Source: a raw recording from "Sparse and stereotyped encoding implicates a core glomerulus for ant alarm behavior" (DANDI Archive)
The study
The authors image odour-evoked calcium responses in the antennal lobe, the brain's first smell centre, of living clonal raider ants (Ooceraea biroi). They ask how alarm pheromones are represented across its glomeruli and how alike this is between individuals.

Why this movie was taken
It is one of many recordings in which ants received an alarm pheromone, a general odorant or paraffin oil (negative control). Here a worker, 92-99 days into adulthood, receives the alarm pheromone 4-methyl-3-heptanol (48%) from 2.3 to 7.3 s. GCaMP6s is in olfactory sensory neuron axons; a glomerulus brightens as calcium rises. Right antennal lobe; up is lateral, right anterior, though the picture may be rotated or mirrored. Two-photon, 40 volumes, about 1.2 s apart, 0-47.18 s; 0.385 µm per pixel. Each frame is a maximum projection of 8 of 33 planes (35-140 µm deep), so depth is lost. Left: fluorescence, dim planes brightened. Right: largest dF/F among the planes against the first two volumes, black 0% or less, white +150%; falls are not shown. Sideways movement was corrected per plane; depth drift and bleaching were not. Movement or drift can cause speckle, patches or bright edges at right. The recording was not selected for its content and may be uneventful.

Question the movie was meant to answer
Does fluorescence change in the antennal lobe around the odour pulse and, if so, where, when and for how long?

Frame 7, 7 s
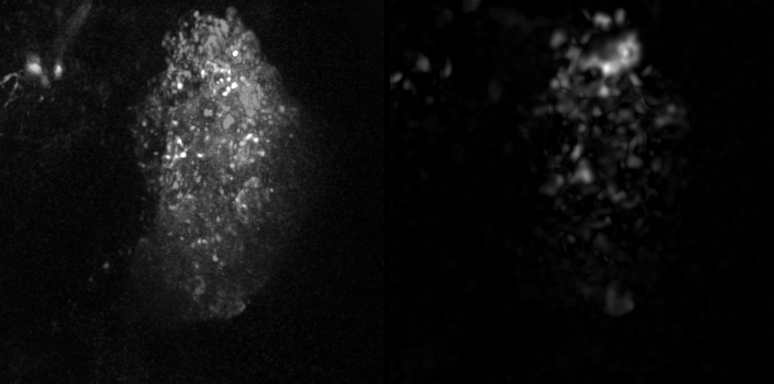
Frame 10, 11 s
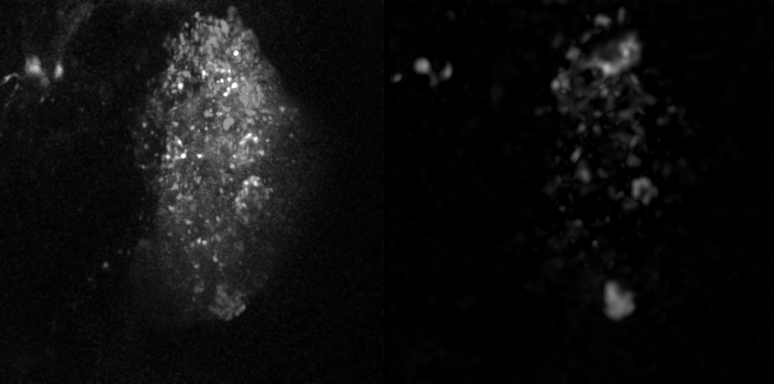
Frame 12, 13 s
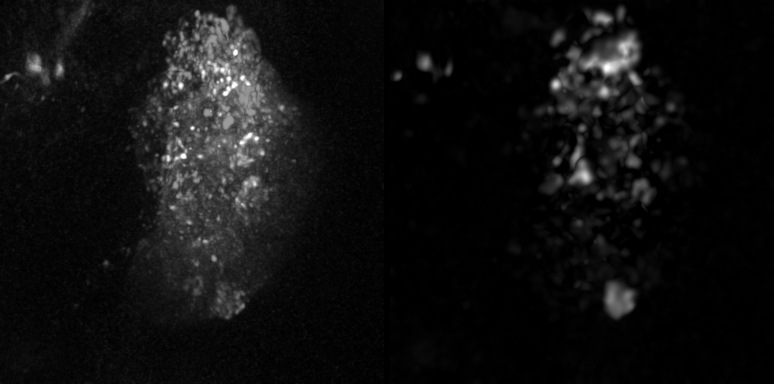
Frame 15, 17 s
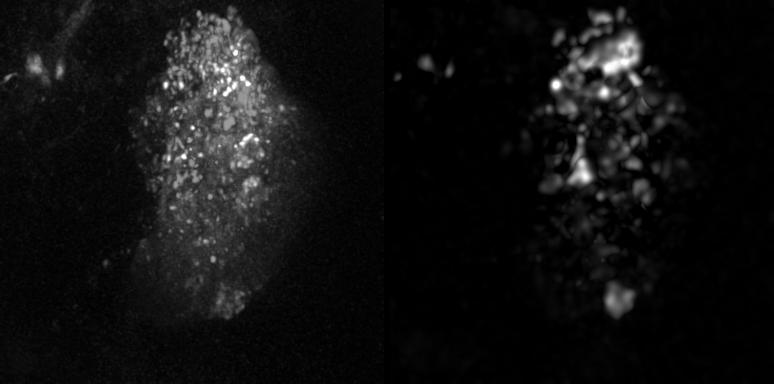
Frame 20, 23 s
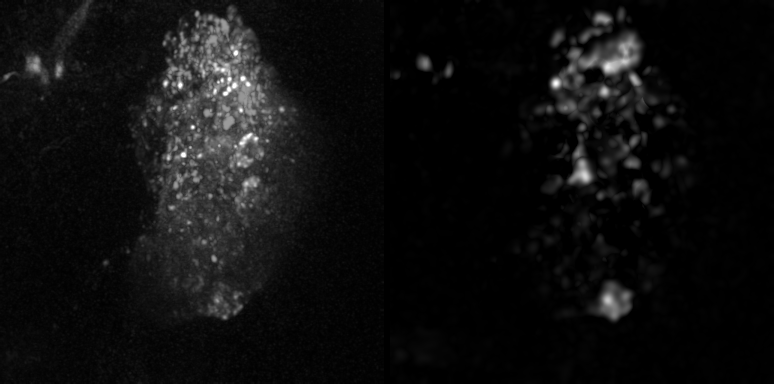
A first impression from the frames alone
Only two compact glomerulus-like sites rise late in or after the pulse and then fade, one after the other. Frames: the medial-tip patch is faint at 7 s, strong at 8 s and shrinks from about 24 s. The ring begins at 10 s, is complete at 11 s and is weak by 29 s. Neither follows the lateral arc, which stays bright to 47 s. Inference: these are the best candidates for sensory axons admitting calcium in response to 4-methyl-3-heptanol. The lag of one to two volumes could reflect receptor sensitivity, axon firing dynamics or displacement. So sparse and staggered an input would be useful for asking whether onset order helps encode the alarm odour.

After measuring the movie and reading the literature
Two alarm-scent glomeruli light up, slightly staggered
When this ant smelled an alarm pheromone, two small spots in its smell centre lit up around the end of the odour pulse and faded over about 20 seconds; the innermost spot was one to two seconds ahead at half-height in 3 of 3 recordings of this ant, but in another ant the two rose together.

The test this claim most needs, paraffin oil in the same ant, could not be run, and nor could registration in depth, because the movie is a maximum projection. What follows is limited by both.

Ants were given an alarm pheromone while calcium was imaged in the sensory axons of one antennal lobe. Two compact sites brighten around the end of the pulse and fade. A whole-lobe search ranked the medial tip first and the mid-lobe ring second. The tip roughly doubles in raw fluorescence and looks like a textured glomerulus. The ring is weaker, only the 98th percentile of lobe discs, and late on just its upper spot remains, so drift is mixed into its fade. The lateral arc rises earlier and never returns; that looks more like drift than odour response (inference).

Repeats support real odour responses. Both sites rise in 3 of 3 recordings of this ant, two with heptanol and one with hexanol. Of two other ants at 48%, one shows a strong pair and one a mid-lobe site with a weak tip. A fourth ant, at 12%, shows neither; dose and ant are confounded.

The late start needs no special physiology. The same laboratory describes a 3 s delivery delay and takes frames 1-5 as baseline.

The stagger survives partly. In this ant the ring trails the tip at half-height in 3 of 3 recordings, by 1.4, 2.3 and 2.0 s. Planes shown here can differ in scan time by at most 0.76 s, and the lag keeps its sign over every threshold, plateau window and disc size tried. Against it: the noise interval of the first lag reaches 0.6 s, early-threshold lags are partly within the scan bound, the left panel does not show the ring in the repeat, and one of two other ants has no lag. Taking the largest value over planes, with drift, could also distort a weak ring trace.

The fading is not sequential in this movie. In the other four 48% movies the tip falls first in 4 of 4. 'Only two sites' is a statement about this clip: hexanol recruits more in the same ant.

Sparse alarm-pheromone responses are the known result: the source's title says so, and the follow-up, PMC11265976, names PG_a, PG_b and G1-G4. Glomerulus-dependent timing is known in Camponotus and mouse. What remains as possibly new is a within-ant rise order between two alarm glomeruli; its cause is untested, and the source paper, which I could not read, may plot it. Fitting rise times in all 33 planes with true plane times, paraffin included, would settle it.

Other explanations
1. Depth drift or movement made both rises (about 8%; ring alone about 15%). For: correlation falls to 0.87; arc, triangle and spots persist as drift would give. Against: same two places, same frames, 3 of 3 recordings. Three-dimensional registration was not possible: the movie is a projection.
2. Scan timing made the stagger (about 10%). For: at the 20% threshold the lags (0.5-1.5 s) are partly within the 0.76 s bound. Against: half-rise lags exceed it; a fixed scan offset shifts a trace but does not slow it.
3. Drift, the maximum projection or the maximum over planes slows the ring only in appearance (about 25%). For: in the heptanol repeat the left panel shows no ring rise (-11 to +2%), as a brighter plane may mask it; ring fluctuation follows the lobe-wide signal in two of the three (0.57, 0.74). Against: slow rise in 3 of 3, and in the left panel of the hexanol movie.
4. Airflow or solvent response (about 5%). Against: no rise at 12%, though in another ant; the follow-up's protocol required a flat paraffin baseline.

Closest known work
Nearest: PMC11265976 (opened). Same: species, GCaMP line, 48% 4-methyl-3-heptanol, few responding glomeruli, responses after frame 5, time courses plotted. Differs: 2 weeks and 2 months old, with 90-day data added; compares areas under the curve; no onset-order comparison found.
PMC2841603 (opened). Camponotus ant: peaks range from 200-400 ms after onset to several hundred ms after odour end, with decay over seconds. Same: staggered glomerular timing in an ant. Differs: projection neurons, general odours.
PMC6397951 (opened). Mouse juxtaglomerular cells: onset depends on glomerulus, within about 150 ms.
PMC6147046 (not opened; abstract). Millisecond spike latencies in fly receptor neurons.
Left as new: only the reproducible tip-ahead-of-ring rise in sensory axons of this one ant.

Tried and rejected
Sequential fading: rejected in the main movie, where the ring falls no later than the tip. Correction to my first report, which said the order flips in three of the other four 48% movies: the tip falls first in 4 of 4 (29.0 v 35.1, 18.1 v 25.4, 30.2 v 36.3, 24.2 v 27.8 s; same order smoothed). Ring drift in the main movie may hide this.
'Only two sites': holds for this movie under one score. The heptanol repeat has more blobs; hexanol adds site A (167%), stronger than the ring (113%), and B (115%), about equal.
Tip-first as a rule: rejected, 0.1 s (-0.6 to 0.7) in one ant.
Left-panel ring timing in the repeat: unusable. Scan skew 'up to 1.2 s': replaced by 0.76 s for the planes shown. The tip in hexanol scores only the 97.2nd percentile, because A and B dominate. 12% sites were placed by guess; the map shows no comparable blob. A check had an integer overflow; redone in a check.

